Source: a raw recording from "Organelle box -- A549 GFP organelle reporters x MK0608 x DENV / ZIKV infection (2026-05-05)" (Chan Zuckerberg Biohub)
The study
Live human A549 lung adenocarcinoma cells, each well with one GFP organelle marker and one mCherry virus reporter, are imaged every 6 h with or without dengue or Zika virus, in MK-0608 (an inhibitor of viral genome replication) or its solvent DMSO.

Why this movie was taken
It is one field of the uninfected, drug-treated arm (MK-0608, 30 µM), a control for the drug alone; sister movies show uninfected cells in DMSO and Zika-infected cells in DMSO. Top left: GFP-G3BP1, a stress granule marker (maximum projection, which may not span the full cell depth). Top right: label-free phase, one plane. Bottom left: mCherry pAL17, a Zika translocation sensor; from general knowledge, not the record, such sensors sit in the endoplasmic reticulum and move to the nucleus when cut by viral protease. Bottom right: merge, GFP green, mCherry magenta. Spinning-disk confocal; 0.353 µm per pixel; 4 frames at 0, 6, 12 and 18 h after the first. When the drug was added is not stated. Fluorescence has gamma 0.7, fixed contrast and possible saturation; bleaching, drift and focus are uncorrected. Cells can move, divide or detach unseen between frames.

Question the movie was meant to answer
In uninfected cells given MK-0608, do G3BP1 distribution, the sensor's location and brightness, or cell number and shape change over 18 h, and if so how?

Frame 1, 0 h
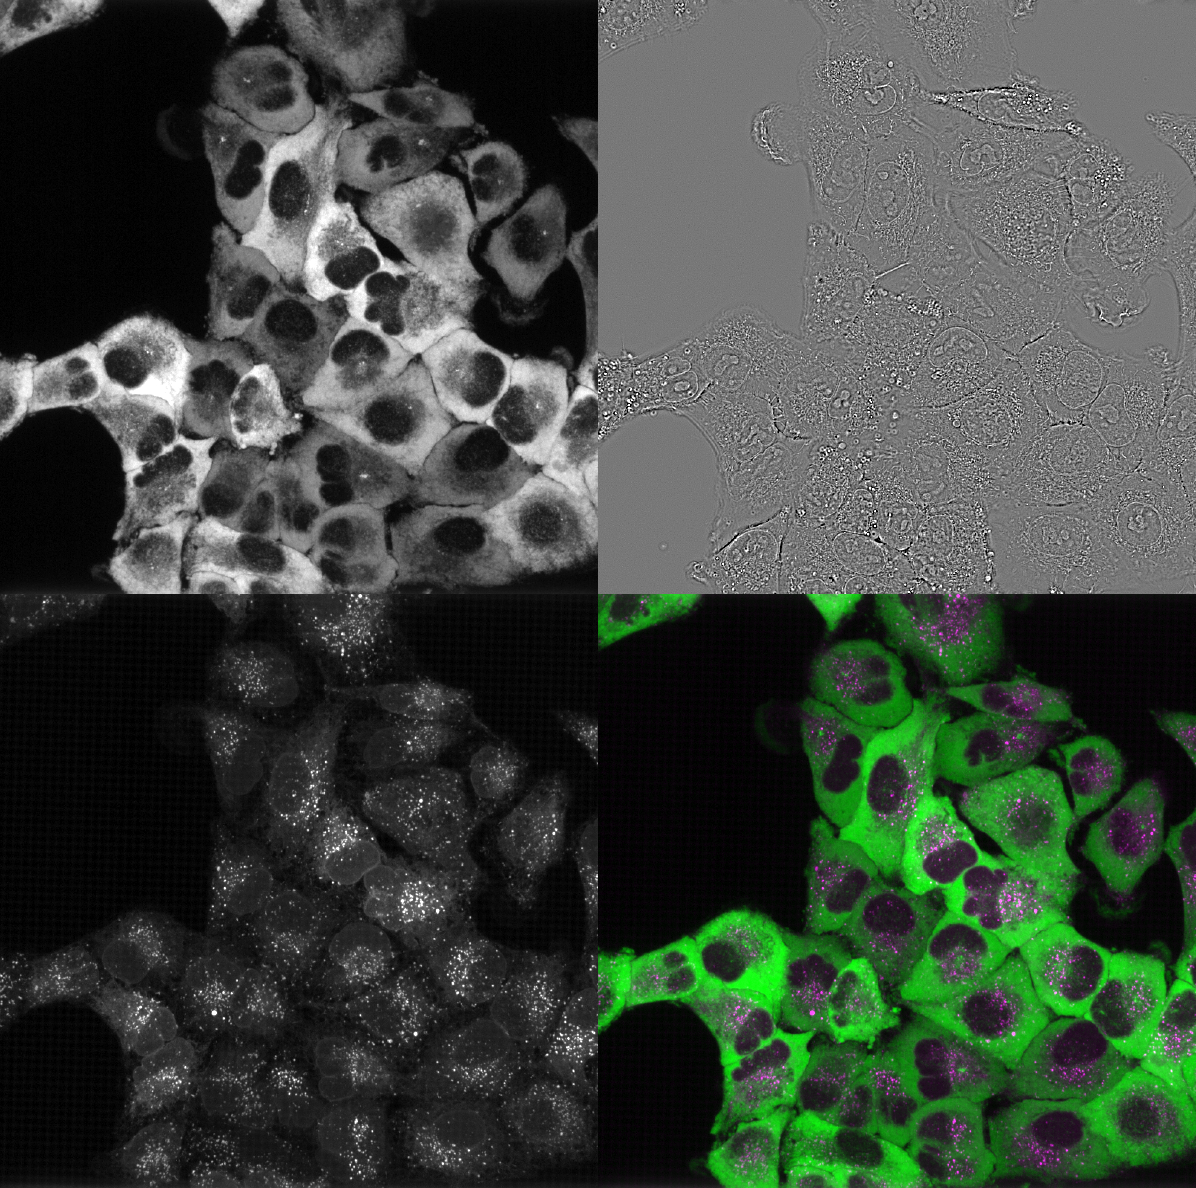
These A549 cells form an epithelial patch with open substrate around it, and they test what MK-0608 does when there is no virus to inhibit. The drug is an adenosine analogue that blocks the viral RNA polymerase, so uninfected cells lack its intended target; any change here would suggest an off-target effect or simply time in culture.

G3BP1 is an RNA-binding protein that is normally dispersed in the cytosol. When stress stalls translation, released mRNA drives it to condense into stress granules. Here it fills the cytoplasm smoothly and is largely excluded from nuclei, so the cells show no widespread stress response. A few carry small bright specks beside the nucleus, too few and small for a typical stress granule response. Brightness differs severalfold between neighbours, probably reflecting reporter expression.

The sensor should stay at the endoplasmic reticulum without viral protease. It gives a faint haze with some nuclear outlines, plus many bright perinuclear puncta, and no nucleus stands out as filled. The puncta are possibly lysosomes, where mCherry resists degradation, or sensor aggregates.

Most cells are spread and in contact, though many nuclei are lobed or split and one small, bright cell has a ragged edge. With dosing time unknown, this frame may not be a pre-drug baseline.

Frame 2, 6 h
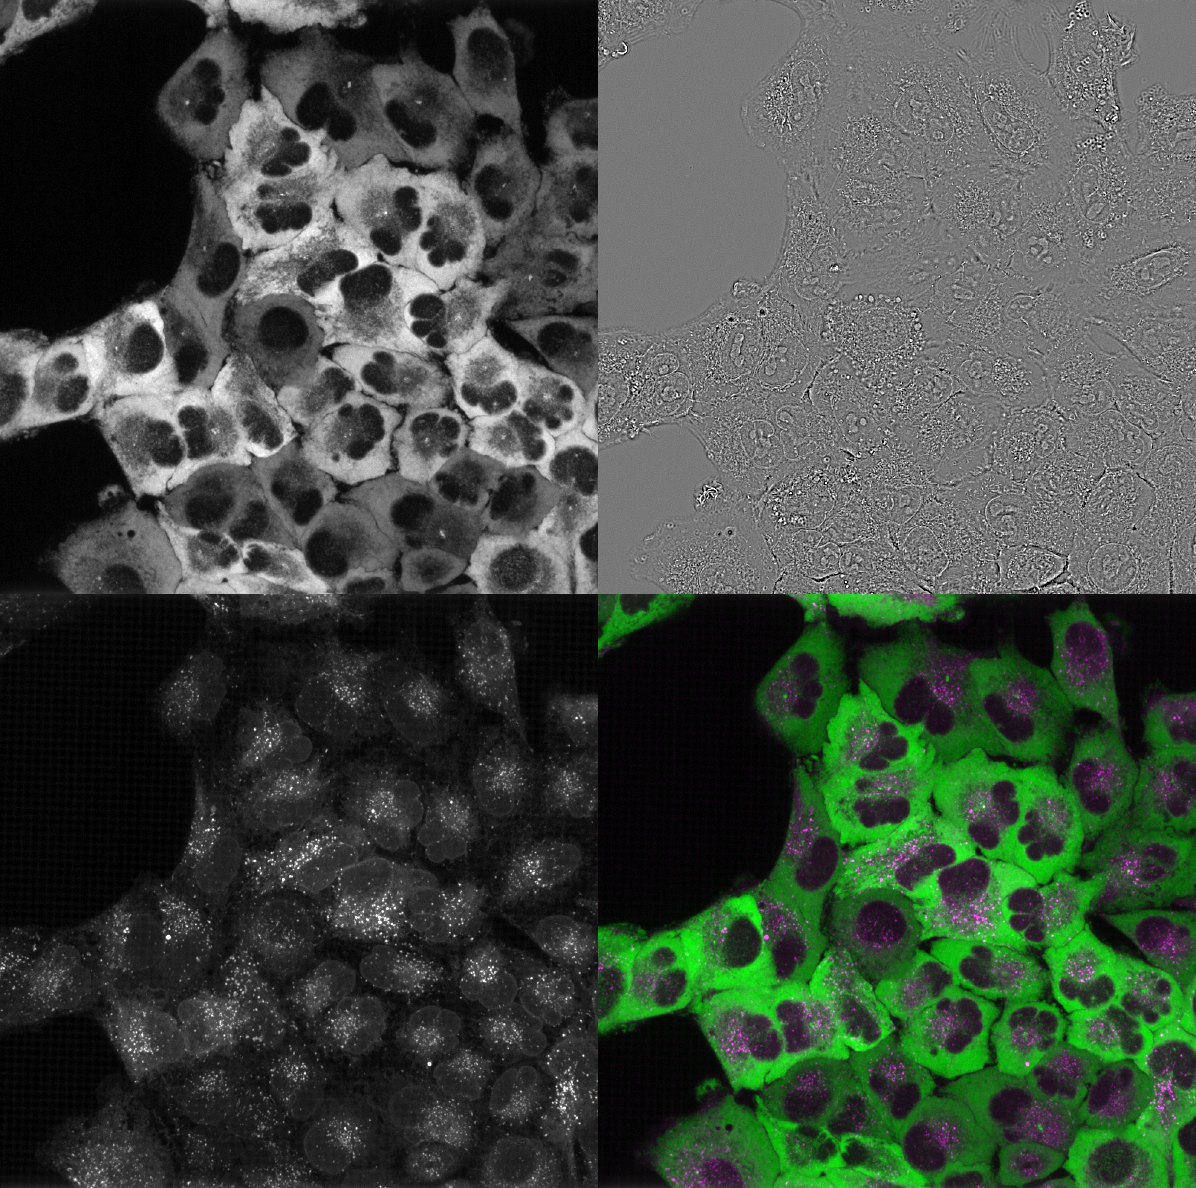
The epithelial patch spreads and gains cells. It covers about 76% of the field, up from 66%, and visible nuclei rise from the high thirties to the high forties as smaller cells close the gaps on its crowded side. Division probably contributes, since several adjacent pairs match in G3BP1 brightness and shape, and migration into the field may add cells too; six hours between frames hides most lineages. MK-0608 causes no obvious cell loss. Even the small ragged cell has probably survived: an elongated, equally bright cell now lies almost in its place, as if it had spread.

Lobed, horseshoe-shaped nuclei look more common. Many wrap around a cytoplasmic pocket holding one or two tiny G3BP1 specks, which suggests a centrosomal site better than stress granules. Recent exit from mitosis could produce this nuclear shape. The drug is not required for it, because uninfected DMSO cells in sister movies carry the same lobed nuclei.

G3BP1 otherwise remains dispersed, so no widespread stress granule response appears. The sensor keeps its perinuclear puncta and faint nuclear rims without filling nuclei, as expected without viral protease.

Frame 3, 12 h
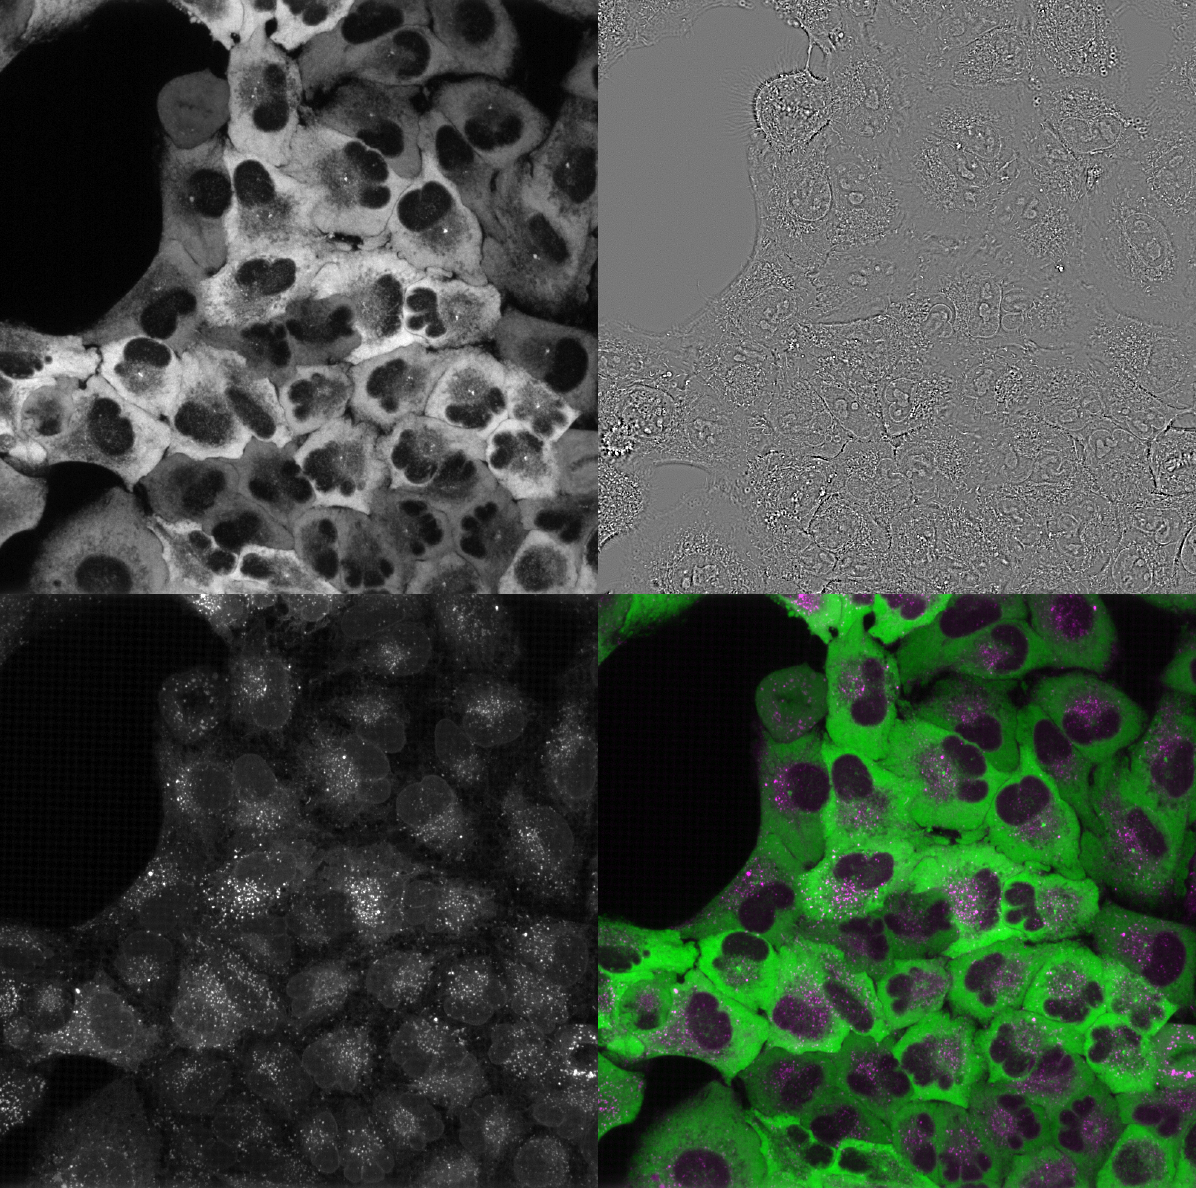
The A549 cells keep cycling in MK-0608, and two are caught in metaphase. One, on the border of the upper gap, has rounded up with fine retraction fibres still tethering it to the substrate; the other lies at the edge of the field on the patch's crowded side. With the nuclear envelope gone, G3BP1 floods each cell and leaves only a thin dark bar, the chromosome plate. Sensor puncta ring a clear central zone around the plate, as membranes kept out of a spindle should. In the first cell two faint G3BP1 specks lie to one side of the plate, possibly near a spindle pole.

In mid-patch, the dim, rounded cell with one large smooth nucleus at 6 h appears replaced by two equally dim neighbours with lobed nuclei. They are probably its daughters, which supports recent mitotic exit as one source of lobing.

The lower gap narrows as cells spread or move in, and the patch covers about 83% of the field with just over fifty nuclei. Beside that gap, a small, compact, heavily blebbed body lies against a rounded cell cupped by its neighbour. At least one of these is probably dying, though blebbing can also follow division. G3BP1 stays dispersed apart from one or two juxtanuclear specks per cell, and no interphase nucleus fills with sensor.

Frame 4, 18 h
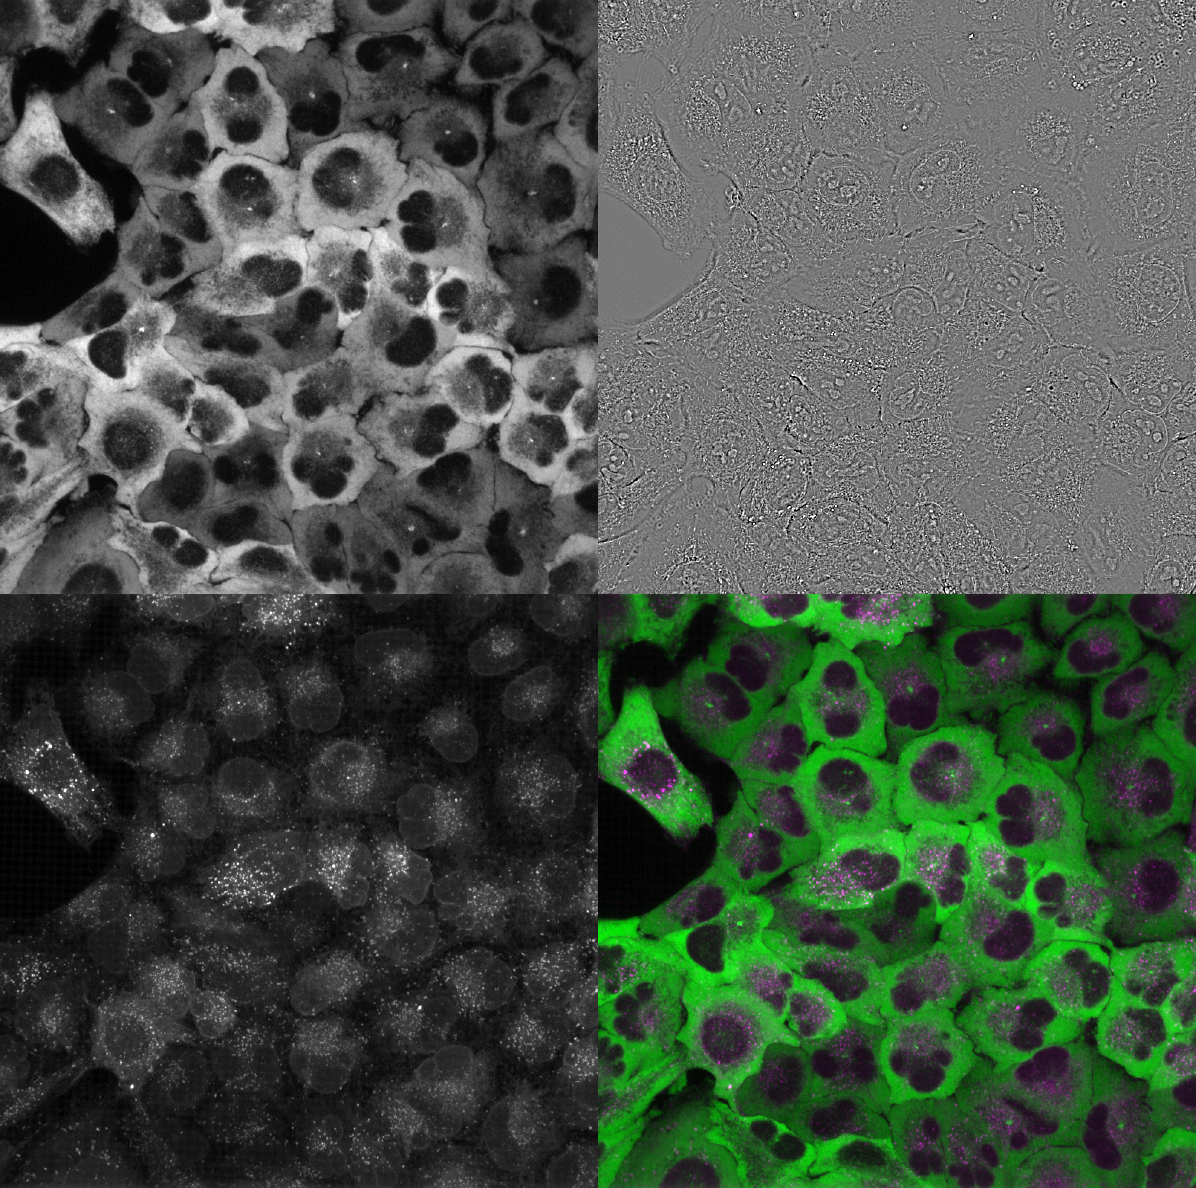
The A549 patch keeps proliferating and closing over its open substrate, now covering about 96% of the field with a little over sixty visible nuclei. The nuclei have multiplied only slightly faster than the covered area has grown, so the cells mostly fill space and pack only modestly tighter. The lower gap is nearly sealed, and a bright, elongated cell with a ragged trailing or retracting edge occupies the upper one, probably having migrated in.

Mid-patch, one strongly G3BP1-positive, puncta-rich cell appears to have become two smaller neighbours with lobed nuclei, each carrying a share of the sensor puncta, as expected if division partitions them. The metaphase cell at the upper gap is gone, and two equally dim, spread cells with nuclei pressed together now lie close to its place, probably its daughters. The blebbed body by the lower gap is gone too, its site taken by spread cells.

G3BP1 stays dispersed; a few cells show clustered juxtanuclear specks, but no widespread stress granules form. No nucleus clearly fills with sensor. Over 18 h, MK-0608 thus causes no obvious toxicity, stress granule response or sensor translocation here. Uninfected DMSO fields gain cells and cover substrate at a similar pace, so slower growth is not evident.

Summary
MK-0608 targets viral RNA polymerase, so uninfected A549 cells test its effects on the host. G3BP1 normally stays dispersed in cytosol and condenses into granules when translation stalls. The sensor should remain outside nuclei unless viral protease cuts it.

At 0 h the cells form a patch with open substrate around it, G3BP1 fills the cytoplasm, and the sensor forms perinuclear puncta with faint nuclear rims. By 6 h visible nuclei rise from the high thirties to the high forties, through division, migration or field drift, and more nuclei look lobed. At 12 h two cells are in metaphase, their chromosome plates dark against flooding G3BP1, a dim round cell appears replaced by two lobed neighbours, and a small blebbed body suggests one cell death. By 18 h a little over sixty nuclei are visible, the lower gap is nearly sealed, and a dim pair, probably daughters, lies close to where one metaphase cell was. No widespread stress granules or nuclear sensor filling appear.

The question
The movie, read beside its sister movies, largely answers no. All four frames show G3BP1 dispersed, apart from small juxtanuclear specks, and the sensor punctate and perinuclear: its nuclear signal stays about equal to the surrounding haze. A Zika-infected DMSO field instead develops many G3BP1 granules and sensor-filled nuclei, so such changes would have been seen. Sensor puncta dim by about a quarter over 18 h, but do so as much in uninfected DMSO fields, so bleaching, dilution by division or focus explains it better than the drug. Nuclei increase throughout while cover grows from 66% to 96% of the field, so cells mainly fill gaps and pack only slightly tighter. DMSO fields expand comparably. Lobed nuclei look more common here from 6 h, yet they are also common in DMSO, and another MK-0608 field shows no such rise. These are a few fields from one well per condition with unknown dosing time, so a small drug effect cannot be excluded.

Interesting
First, many nuclei are lobed or horseshoe-shaped around a cytoplasmic pocket, with or without drug. Recent mitotic exit, crowding or aneuploidy could contribute; in breast cancer cells, vimentin gathered in the nuclear concavity causes such shapes (PMC11647624). I am confident of the shape, unsure of the cause. Imaging a nuclear marker every few minutes, scoring lobing by time since division, and staining vimentin would separate these.

Second, one or two G3BP1 specks often sit in that pocket, clearest at 12 and 18 h, and DMSO cells have them too. They may mark the centrosome, or be small condensates or reporter aggregates. I am moderately confident of the position, less of the identity. Co-staining for pericentrin and endogenous G3BP1, plus cycloheximide, which dissolves stress granules, would test this.

Third, sensor puncta dominate over a faint reticular haze without infection and vary strongly between cells. This may be lysosomal turnover leaving mCherry, which resists lysosomal proteases (PMC10085801), or sensor aggregation. Lysosomal origin is plausible but untested; LAMP1 co-staining and bafilomycin treatment would help.

